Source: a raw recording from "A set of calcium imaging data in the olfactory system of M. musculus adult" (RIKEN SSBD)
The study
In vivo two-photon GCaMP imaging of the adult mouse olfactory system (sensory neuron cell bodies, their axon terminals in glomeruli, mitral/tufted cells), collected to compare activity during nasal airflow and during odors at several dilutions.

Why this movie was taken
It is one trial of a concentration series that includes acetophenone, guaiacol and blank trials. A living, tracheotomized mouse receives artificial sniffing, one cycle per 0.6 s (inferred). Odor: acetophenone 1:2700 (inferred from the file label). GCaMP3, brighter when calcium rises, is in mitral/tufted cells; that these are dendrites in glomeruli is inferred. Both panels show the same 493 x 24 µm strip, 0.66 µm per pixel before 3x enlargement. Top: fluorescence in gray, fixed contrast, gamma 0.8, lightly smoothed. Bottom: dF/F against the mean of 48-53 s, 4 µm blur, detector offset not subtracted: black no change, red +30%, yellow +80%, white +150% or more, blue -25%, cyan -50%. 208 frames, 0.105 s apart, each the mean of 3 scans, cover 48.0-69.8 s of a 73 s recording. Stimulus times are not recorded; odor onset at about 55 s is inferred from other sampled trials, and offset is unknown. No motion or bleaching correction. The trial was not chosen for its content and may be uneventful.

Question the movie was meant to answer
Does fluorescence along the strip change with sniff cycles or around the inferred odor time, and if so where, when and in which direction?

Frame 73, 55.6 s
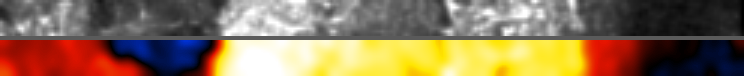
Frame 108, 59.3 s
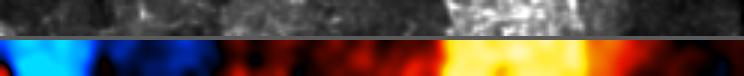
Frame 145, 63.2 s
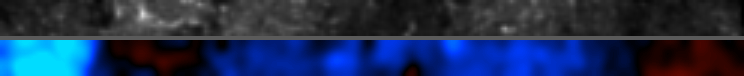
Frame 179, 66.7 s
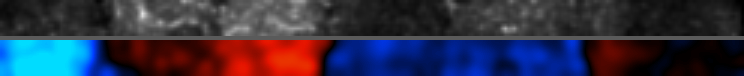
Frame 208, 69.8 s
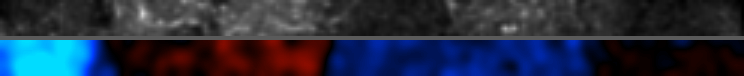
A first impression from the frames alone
After odor, one glomerulus rebuilds outsized sniff pulses while its partner stays low. Seen: both middle territories jump together at 55.0 s and both fall toward their means by about 58 s. From 63.5 s only one pulses again, growing sniff by sniff to nearly +60% at 66.5 s and then shrinking, with a sharp border to its partner, which remains below its mean. The slow rise and fall over several seconds is not a simple rebound at offset. Earlier notes say it returns later after 1:900 and not within the recording after 1:100. Inference: as odor washes out of the mucosa, receptor neurons that were adapted or blocked could pass back through their effective concentration range. Post-inhibitory rebound or short-term potentiation of airflow input are alternatives.

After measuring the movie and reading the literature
Silenced smell unit rebounds seconds after odor ends
In one mouse, one cluster of nerve endings in the smell center fell quiet during an odor and then, after the odor ended, pulsed with each artificial sniff at more than twice its usual size, about three seconds later when the odor was three times stronger, while an equally odor-driven neighbor stayed below its normal level.

Seen: in this strip of mouse olfactory bulb, acetophenone at 1:2700 makes two neighbouring glomeruli jump together at 55.03 s and fall while odor continues. After odor ends both dip. One then rebuilds: its per-sniff pulses grow from 0.13 to 0.68 over about nine sniffs, 2.4 times its pre-odor pulse, and ease slightly. The border is about 5 um wide. The partner's mean stays below baseline, but its pulses return, which the first reader missed.

Count: the rebuild occurs in 2 of 3 acetophenone trials and 0 of 2 controls. At 1:900 it comes 3.15 s later; at 1:100 it is not seen before the movie ends. Exponential clearance would place it at about 72-73 s there, an extrapolation from two points. Of nine glomerulus-trials that collapse during odor, only two overshoot, both in this glomerulus. So this is one glomerulus in one mouse, not a rule for silenced glomeruli.

Not produced by processing, as far as can be tested: registration gives 0-1 px, the rise is confined to one region, and averaging and display scaling are the same in the flat controls.

Untested: the cause. No axon imaging, odor measurement or repeats exist here. The best explanation is delayed recovery of receptor neurons from block or adaptation as odor or its current decays. Lateral inhibition is less likely as the sole timer, since active neighbours stop within about 0.2 s of each other at the two doses.

Sniff timing gives limited support. Rebuilt pulses run 63-77 degrees early relative to the right-end region in the same window, against +3 to +11 degrees in controls, and pulse-size variation did not produce such an advance. Against this, absolute phase depends strongly on the assumed sniff frequency, so a close match to odor timing is not shown; and the partner, which does not overshoot, also runs 31-49 degrees early.

Known: a 2024 paper reports a delayed rebound in the most sensitive mitral/tufted glomerulus, later for stronger odor, and models it as depolarization block in receptor neurons. What is left as new is the sniff timing and the contrast with an equally driven partner. The reader's washout idea is thus plausible but not distinguished from slow decay of receptor current, and its delayed, dose-dependent rebound is already in print.

A separate oddity, at 1:100 only: another glomerulus keeps pulsing after odor far out of step with its earlier rhythm, by 126-173 degrees. The record holds no paper text, and the probable source paper could not be opened.

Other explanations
1. Release from lateral inhibition, or bulbar post-inhibitory rebound (about 17%). For: G4-G6 are active until about 61.5-62.5 s, and no axons were imaged. Against: G4 half-falls at 61.65 and 61.86 s, only 0.2 s apart, while the rebuild differs by 3.15 s. Slow dose-dependent inhibition remains possible.

2. Potentiated or disinhibited response to plain airflow (about 12%). For: rebuilt pulse map matches the pre-odor map, r=0.87; G3 and G1 also run early after odor, so odor may leave a phase shift without odor drive. Against: the advance is 63-77 deg relative to G6. Natural pulse-size variation moved phase little: G2 over 0.62-1.18x, slope +16 deg per unit, i.e. later not earlier; G0 over 0.71-2.61x, -12 deg per unit. G2 was never 2.4x larger without odor, so this is an extrapolation.

3. Inverse agonism or antagonism at the receptor, then recovery (about 4%): explains a dip, not the overshoot.

4. Motion, focus, bleaching, display, splice or averaging (under 1%): single-region border, 0-1 px registration, dose-shifted repeat. The 310 px offsets in a check were failed correlations; bounded search gave 0-1 px.

5. Spontaneous coincidence (about 1%): controls flat, but only one trial per dose.

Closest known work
PMC11633753 (opened in passages; Sci Adv 2024): nearest. Same: mouse mitral/tufted glomerular calcium; the most sensitive glomerulus falls to or below baseline during strong odor, then shows a delayed rebound whose delay grows with stimulus strength (Fig. 2H, 2K by caption). Fast adaptation is also in receptor axons and survives GABA-B and D2 block; a receptor-neuron model attributes drop and rebound to depolarization block. Differs: ethyl tiglate; no sniff-resolved phase in the passages read; no adjacent co-driven glomerulus without rebound in the passages read. Left as new: sniff timing of the rebound and the G2/G3 contrast, in one mouse.

PMC13066794 (opened in passages): persistent OFF responses in mouse and locust, acetophenone included, anticorrelated with ON; concentration scaling stated as untested.

PMC11908152 (opened in passages): non-monotonic mitral/tufted glomeruli, attributed to inhibition; no post-odor rebuild in passages seen.

PMC7335155 and PMC4585128 (not opened; abstracts): antagonism in receptor neurons; habituation from reduced peripheral input.

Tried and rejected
Rejected as causes: drift, saturation, bleaching, blank timing, end of neighbouring activity as the sole timer, different dendrites lighting up (pulse maps correlate 0.87 with pre-odor and 0.81 with odor-onset maps). A global clock shift is rejected only by comparison with G6: absolute phases move about 15 deg for each 0.0025 Hz, so my earlier claims of a 71-82 deg advance closely matching odor phase, and of a stable clock judged from G4 and G6 alone, were too precise; G1, G3 and G5 shift as well. Could processing create it? Three-scan averaging (0.105 s, about 63 deg of a cycle) and slow GCaMP3 blunt pulses and limit phase detail, but apply equally to all regions and trials. The dF/F baseline sets the zero level, not a later rise; the gray panel shows the rise too. Excerpting ends the movie at 69.8 s and could hide a 1:100 rebuild. Not testable: same-dose repeats.

